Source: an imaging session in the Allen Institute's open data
# Motor cortex stirs as a reward approaches, and slows its arrival

As a water spout crept toward this mouse, the upper layers of its motor cortex grew more and more active. Ordinarily that would be harmless. Here the same neurons were steering the spout, under a rule in which a general rise in activity slowed it down. The cortex's response to the approaching water therefore delayed it. Movements of the brain delayed it further, by carrying one of the steering cells out of the microscope's view.

The circuit showed no sign of adapting to the rule in 25 minutes. The session instead suggests what this patch of cortex does by default. It builds up activity as a reward comes within reach and the animal begins to move, and falls quiet once drinking is under way. The build-up is much weaker when the animal appears to lose interest.

## The circuit and the experiment

Layer 2/3 of primary motor cortex is a network of interconnected excitatory and inhibitory neurons. It combines input from sensory cortex and thalamus and passes the result to the deeper neurons that command movement. A brain–computer interface tests how flexible this network is by making reward depend directly on its activity. In the usual version of this task a single neuron moves the spout, and mice raise that neuron's activity within tens of trials while most of its neighbours change little (Daie and colleagues, bioRxiv, 2026).

This session used a population rule. The mouse was an 11-month-old female whose excitatory neurons made the calcium indicator jGCaMP8s, which brightens when a cell fires. A two-photon microscope followed 239 outlined cells, 125 µm deep, about 19 times a second. Setting aside likely duplicates and cells that slipped out of view leaves 222.

After 3.6 minutes of rest and a brief false start, the mouse performed 131 trials, head-fixed in a tube. Each began with a tone. The spout then had 10 seconds to cover about 10 mm in 19 steps, and a lick on arrival released water. It arrived on 85 trials and the mouse drank on 78. The animal evidently knew the spout already, typically licking 0.11 seconds after arrival in the opening trials. Its earlier experience with this particular rule is unknown.

Activity below means the percentage rise in fluorescence over a slowly moving baseline, and changes in it are given in percentage points. "Shared activity" is the median across cells. It includes light from the surrounding mesh of axons and dendrites, the neuropil, so it describes the local tissue as much as the cell bodies. Only 31 cells had prominent calcium transients that stood well clear of it.

## 1. Many cells steered the spout, and their net effect was negative

The rule itself was not saved, but it can be approximately recovered from the "drive", the fraction of time the interface was telling the spout to advance. A weighted sum of all cells predicted the drive about 0.35 seconds later, with a correlation of 0.68 on held-out stretches of the session. Time-shifted controls rarely exceeded 0.17. The best single cell reached 0.34, the ten most influential 0.54, and thirty 0.63.

About half the cells pushed the spout forward and half held it back. The opposing cells were roughly 20% stronger in total. Individual weights are uncertain, agreeing only moderately between halves of the data (correlation 0.56), but both halves gave a negative balance.

That imbalance meant that anything which brightened the whole field worked against the mouse. Within a trial, other things being equal, each extra point of shared activity lowered the drive by about 3.4 points, and the relationship was negative in 61 of 62 mid-session trials. The spout made 3.1 steps per second after the quietest fifth of moments and 0.8 after the most active twentieth. This was a property of the interface. The biology lies in how the cortex behaved under it.

## 2. The population climbs as the spout comes near

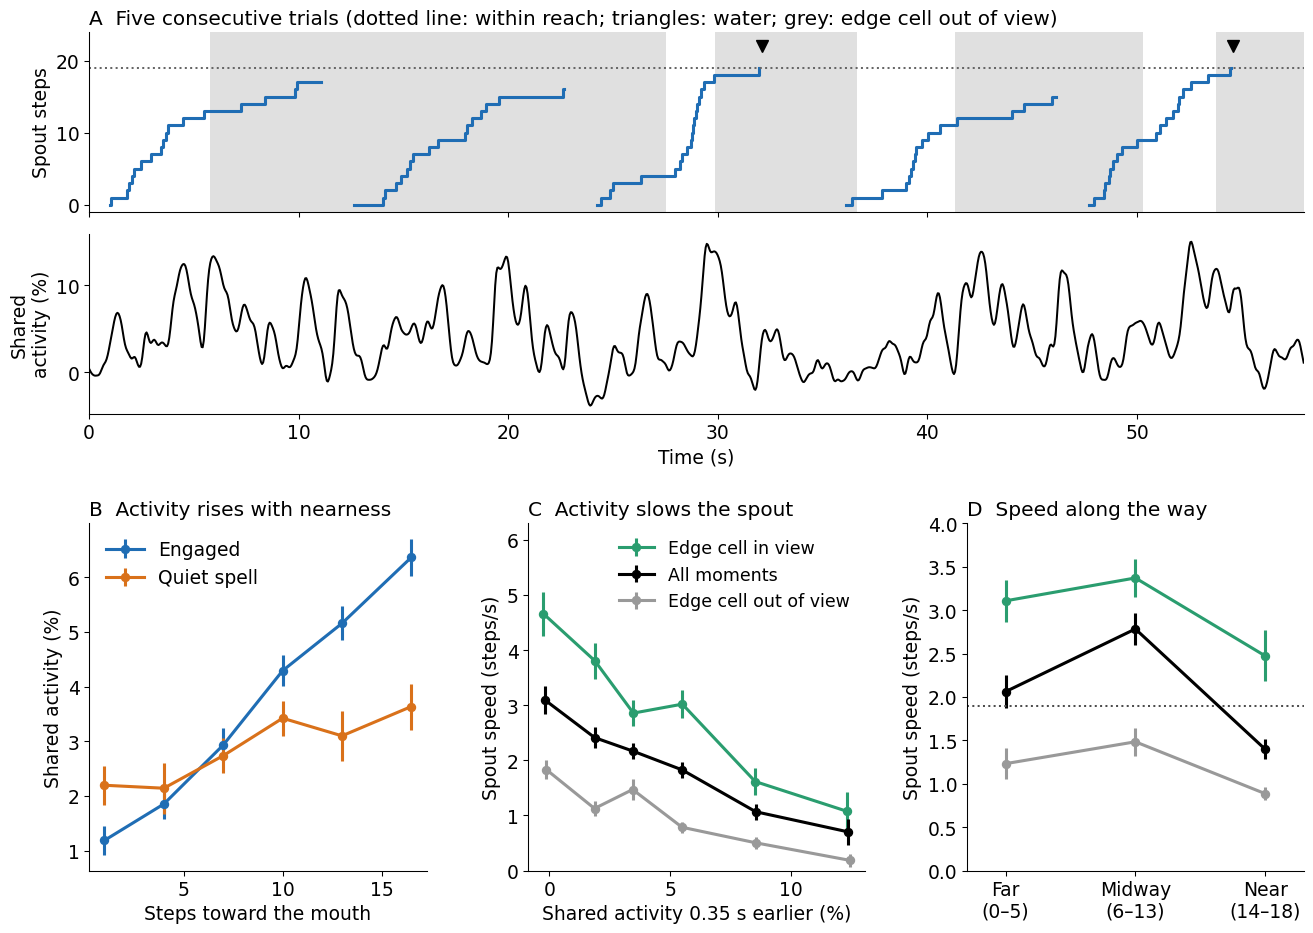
*Spout position and shared activity in five trials (A), the two halves of the loop between them (B, C), and the resulting speed (D, coloured as in C; the dotted line is the average pace needed to arrive). The "edge cell" is a steering cell that often slipped out of view. "Engaged" means trials 23–84, which also supply C and D, and "quiet spell" trials 85–106. Error bars are standard errors.*

The tone, which came a quarter of a second after the spout was sent back to its start, did little to this population. Shared activity changed by −0.3 points, indistinguishable from zero, and fewer than one cell in ten rose.

The approaching spout did much more. In trials 23–84, when the mouse was working steadily, shared activity averaged 1.4% with the spout in its first five steps and 6.0% with it 14 to 18 steps in, before the tongue had touched it. The rise appeared in 48 of the 52 trials that allowed the comparison, including failures that never delivered water. On single trials it came as bursts about a second long. Large bursts occurred 12 times a minute, against fewer than two a minute at rest.

Nearly the whole field took part. Across the first 84 trials, 196 cells rose significantly and three fell. The median cell gained 5 points and the strongest 21. Much of that breadth could be neuropil: only about 30 cells rose by more than their usual coupling to the shared signal would predict, and about as many rose by less.

Distance described the climb somewhat better than elapsed time, accounting for about 20% of moment-to-moment variation on held-out trials against 13%. Without the fast opening trials the margin shrank to 18% against 16%, so a contribution from time cannot be excluded.

The brain, whose position was measured about once a second, also shifted about 2 µm as the spout approached, a sign that the animal was moving. Displacement of the image does not seem to have created the signal, because the climb was just as large, 4.9 points against 5.0, at moments when the brain lay within 1 µm of its baseline position. Movement was close behind, however. The brain tended to shift during and just after a burst, and its position one second later accounted for about half of the climb.

The likeliest explanation is that the mouse senses the spout coming and gets ready, adjusting its posture, face and limbs. In the published task, a pole on the spout reports its position to the whiskers. Sensory input, movement and expectation would then all reach motor cortex together, and this session cannot separate them.

## 3. The climb brakes the spout, but a lost cell cost more

The first two findings together form a negative feedback loop. In trials 23–84 the spout made 2.1 steps per second when far away, 2.8 midway and 1.4 when near. It needed to average 1.9. The 25 failures in this period ended at a median of 16 of the 19 steps. They averaged 9.6 steps in their first five seconds and 5.8 in their last five, and 20 of the 25 slowed down.

The cortex made no distinction between helpful and harmful cells. Those that pushed the spout gained 5.7 points during the approach, and those that opposed it gained 5.3. A cell's weight was unrelated to the size of its climb (correlation 0.04). This is what one would expect of a broad input, or a shared neuropil signal, that arrives regardless of what the interface needs.

A second brake was a fault of the imaging. One influential forward-pushing cell, apparently at the edge of the image, dropped out of view whenever the brain shifted far enough. This edge cell was missing for about half the waiting time in these trials, and the drive averaged 15% without it and 40% with it. It was missing for most of the last two seconds in 20 of the 25 failures. While it stayed in view, the spout eased only from 3.1 steps per second when far to 2.5 when near, still fast enough to arrive.

Both brakes were real. With the edge cell in view, shared activity still slowed the spout from 4.7 to 1.1 steps per second between its lowest and highest levels, and the two brakes contributed about equally to the slowing within failed trials. Overall, though, the lost cell cost more. The spout averaged 2.1 steps per second, and would have made an estimated 2.6 without the climb and 3.2 with the cell always in view. Nor did a large climb mark the trials that failed. It measured 3.7 points on failures and 5.8 on successes.

## 4. Early success came from dim tissue, and no learning followed

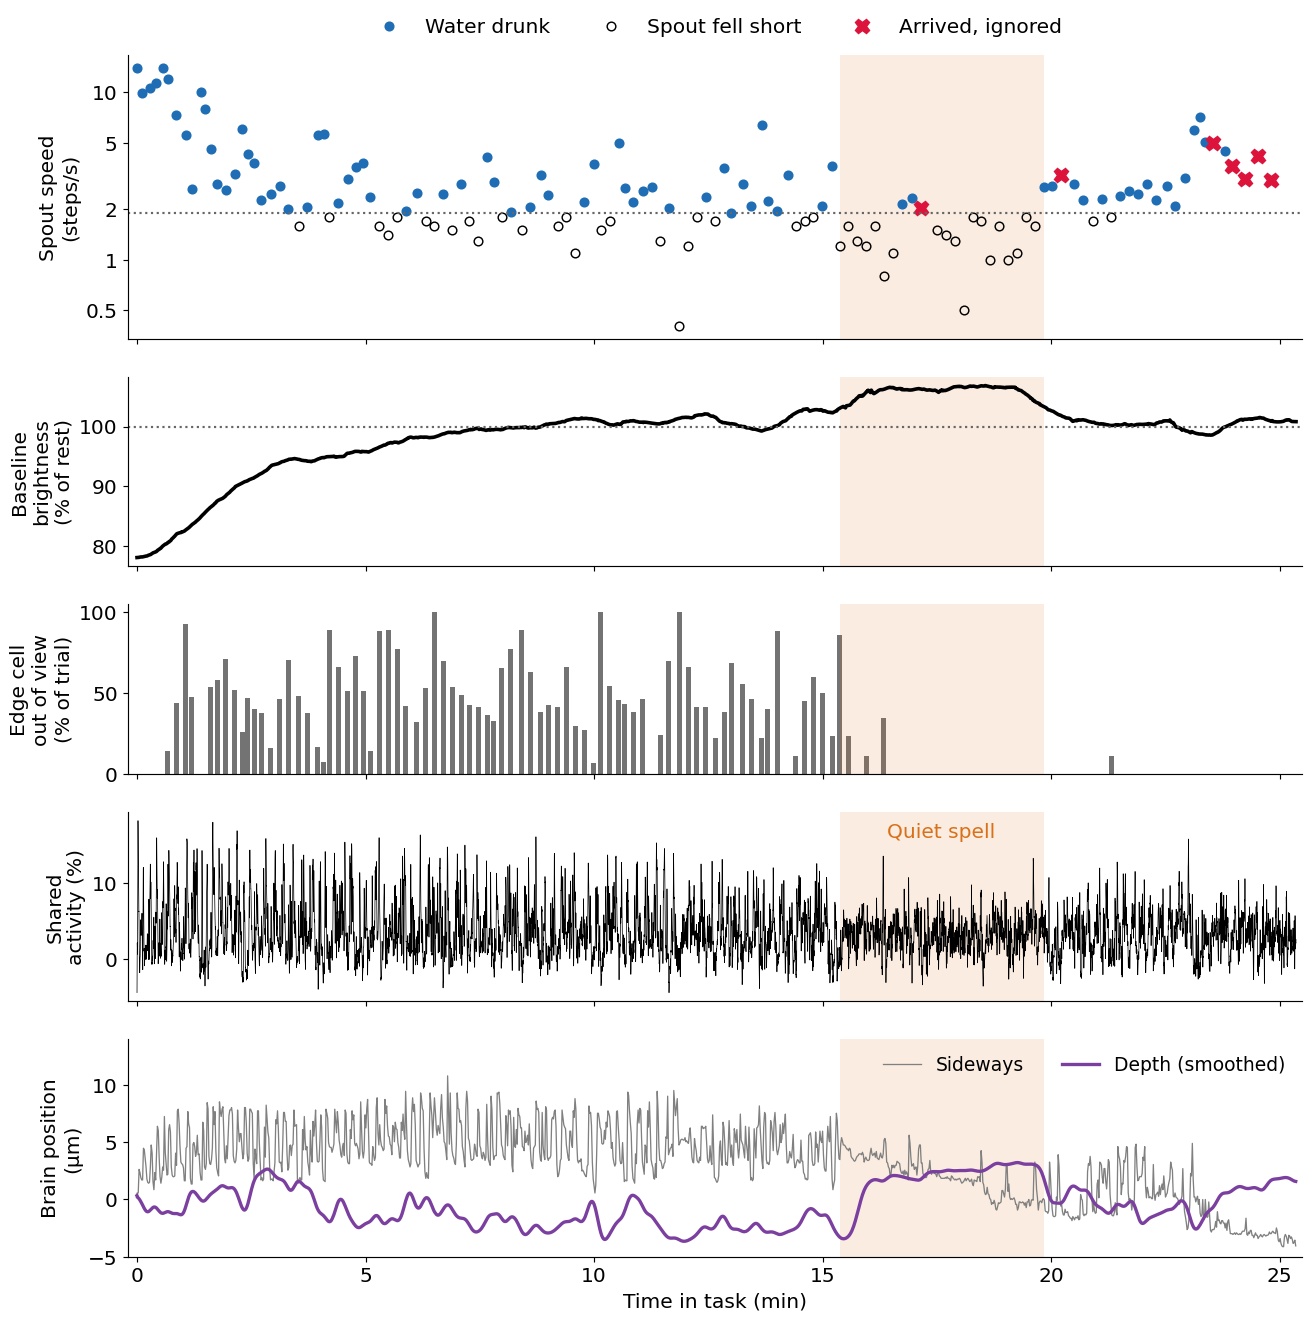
*The whole session. Trials above the dotted line in the top panel were fast enough for the spout to arrive. Speed falls in the first minutes as the tissue brightens and the edge cell begins to slip out of view. In the shaded spell, large bursts and brain movements both become rare, and the tissue sits at a different depth.*

The mouse won its first 22 trials, and in the first six the spout arrived within two seconds. That looks like mastery, but the whole field was then 20% dimmer than it had been at rest. Under a rule that favoured darkness, the drive was on 88% of the time. Brightness recovered over about seven minutes, and the drive settled at 27%. Loss of the edge cell explains about a fifth of that drop. Given how strongly shared fluorescence affected the drive within trials, the dimming is large enough to explain the rest.

Its cause is unknown. The field had also dimmed by 9% within about 20 seconds during the false start, which suggests something tied to beginning the task. One candidate is blood. Dilating vessels absorb light and can alter two-photon signals even from a fluorescent protein that does not sense activity (Yogesh and colleagues, eLife, 2025). Arousal might have dilated them here, but an optical change or a real fall in background firing is also possible.

After the opening trials, performance was flat. The mouse won 18 of trials 23–53 and 19 of trials 54–84, with a median speed of 2.1 steps per second in both. The counterproductive climb did not shrink, measuring 4.5 points in the first stretch and 4.9 in the second.

Monkeys adapt quickly to interfaces that use their neurons' existing patterns of joint activity, and poorly to those that demand new ones (work by Sadtler and colleagues, discussed by Feulner and Clopath, PLoS Computational Biology, 2021). The rule recovered here bore no more than a chance resemblance to the ten strongest resting patterns, which may have made it hard. The mouse was also winning 60% of these trials without changing anything. Every reward followed the approach of the spout, so the climb may have been reinforced even as it delayed the water. These are guesses, and one short session does not show that the rule was unlearnable.

## 5. Drinking quiets the population, with one striking exception

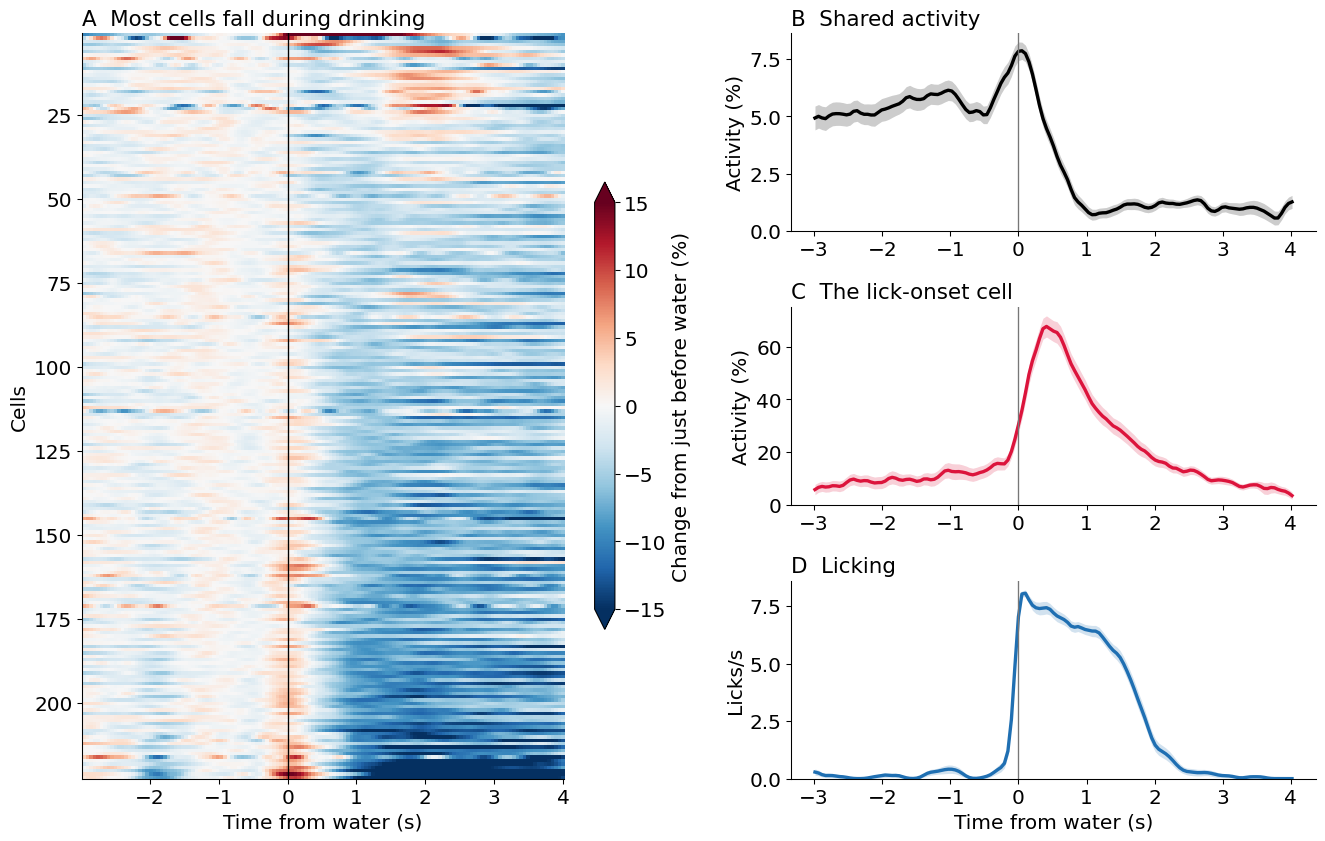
*Activity around the lick that released water. Each row in A is a cell, ordered using half the rewards and displayed using the other half. B and C have very different scales. Shading is the standard error.*

Shared activity peaked at 7.9% within about 50 milliseconds of the rewarded lick and fell to 0.9% one second later, close to its level with the spout far away. The tongue was still working at more than six licks a second. Between one and two seconds after water, 172 of the 222 cells were significantly below their level just before it, neuropil included, and 11 were above. Shared activity fell on 75 of 77 rewards.

The spout was at its closest during this fall, so nearness alone does not excite these cells. Nor does fluorescence simply follow brain position, since the brain remained displaced by about 3 µm while activity collapsed. On failed trials, activity stayed high past the deadline and dropped by 2.9 points around the time the spout was withdrawn.

The shared signal therefore accompanies getting to the water more than consuming it. A plausible mechanism is that a preparatory input ends when rhythmic licking, generated by other circuits, takes over. Local inhibition or a reward-related increase in blood volume could deepen the fall.

One neuron did the opposite. It began to rise just before the rewarded lick, peaked at 68% after 0.36 seconds, and was halfway back down by one second, while licking continued. It responded clearly on 66 of 77 rewards. Its average increase of 49 points was more than four times that of any other cell, and it had almost no influence on the spout.

It may signal the launch of a licking bout more than water itself. Of its 79 large transients, 55 came at rewards, but 15 came with no tongue contact at all. Ten of those occurred with the spout 12 to 18 steps in, when the mouse may have been licking at the air. It produced only one such transient during the whole rest period.

## 6. The response to the spout depends on the animal's state

About 15 minutes in, the circuit changed character for four and a half minutes. Large bursts dropped from 12 to 3 per minute, close to the resting rate, and the brain almost stopped moving. The spout still came near on many trials, but the accompanying climb shrank from 4.7 to 1.6 points. The edge cell now stayed in view 93% of the time, so both brakes eased together. Failed trials made 6.7 steps in their first half and 6.5 in their second.

Calm did not bring success. The tissue shifted about 4 µm in depth during this spell and baseline brightness rose about 6%, which probably slowed the spout throughout. It arrived on only 3 of 22 trials. The mouse then partly recovered, winning 12 of the next 15 trials with a climb of 2.9 points and the edge cell almost always in view. The return of the response argues against simple fading of the indicator.

In the last ten trials the climb was again weak, at 1.2 points, and the edge cell never left the image. The spout moved at 4.3 steps per second, its best sustained pace since the opening, and arrived all ten times. The mouse ignored five of these arrivals, and took about three licks at the others, compared with 13 in mid-session. Satiety or falling arousal may have weakened the link from sensation to action, though neither was measured, and these periods were identified after the fact.

Over the whole session seven arrivals were ignored. Shared activity fell by only 0.5 points after them, against 3.6 points after the 19 arrivals that were collected late in the session, while the rise at arrival did not differ reliably. These few trials suggest that the fall depends on drinking, and that the spout's arrival is not enough to cause it.

## 7. A few dozen cells are enough to tell the stage of the trial

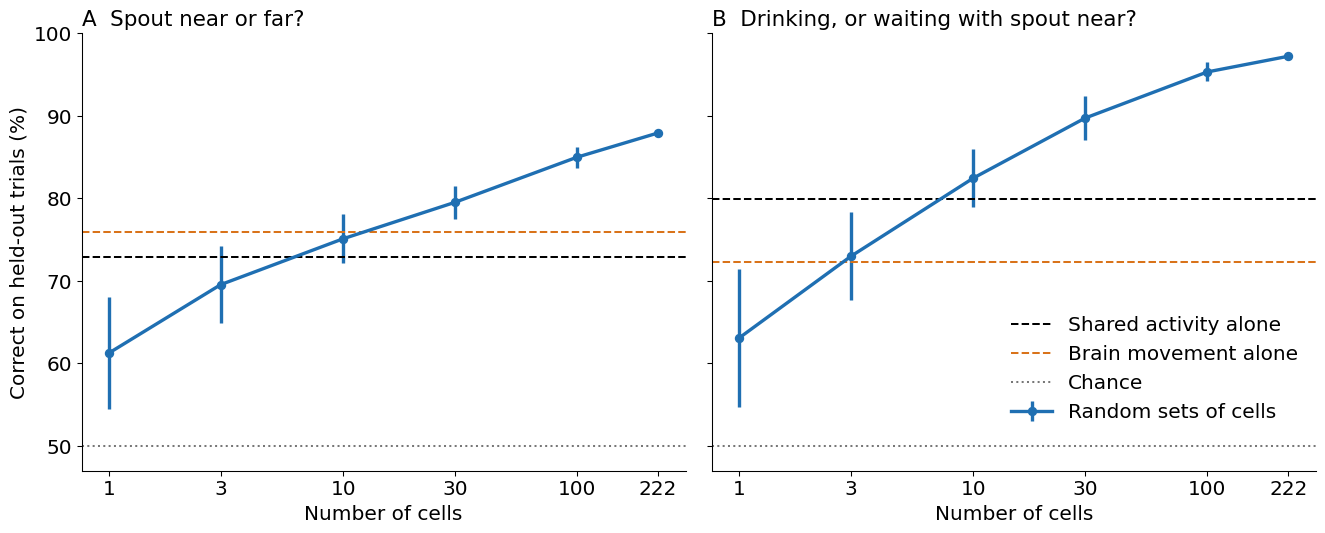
*How accurately half a second of activity identifies the animal's situation, in held-out trials among the first 84. Error bars show the spread across random sets of cells.*

One randomly chosen cell distinguished a near spout from a far one 61% of the time, where chance is 50%. Ten cells reached 75%, thirty about 80%, and all 222 reached 88%. Telling drinking from the wait just before it was easier: 63% with one cell, about 82% with ten, 90% with thirty and 97% with all.

Shared activity alone scored 73% and 80% on these two questions, so differences among cells add information beyond the common rise and fall. Some of those differences may be movement artefact, since brain position alone scored 76% and 72%. With the brain nearly still, the cells still told near from far 82% of the time, while brain position managed 62%. Much of what they report may nonetheless be the animal's own movement: across all moments, brain position did as well as thirty cells on both questions once the following second was included.

Almost no cell was untouched by the task. Only two showed no significant change with the tone, the approach, the first lick or drinking. With the shared signal discounted, that number rose to 52, or 23%, and included a few of the 31 cells with prominent transients. Those few were plainly active, but their own firing followed none of these events detectably.

## What this session adds

In this one mouse, superficial motor cortex was dominated by a broad, state-dependent signal that grew as a reward approached, was closely tied to movement, and ended when the reward was obtained. That signal appeared in cells without regard to their role in the interface, and it persisted for more than 60 trials in which it delayed the water. Success itself depended heavily on the brightness of the tissue and on whether one cell stayed in view. The wider suggestion, which needs testing in other animals, is that an interface inherits the cortex's existing reactions to its own feedback. A rule that opposes those reactions can turn the animal's readiness for a reward into an obstacle to getting it.

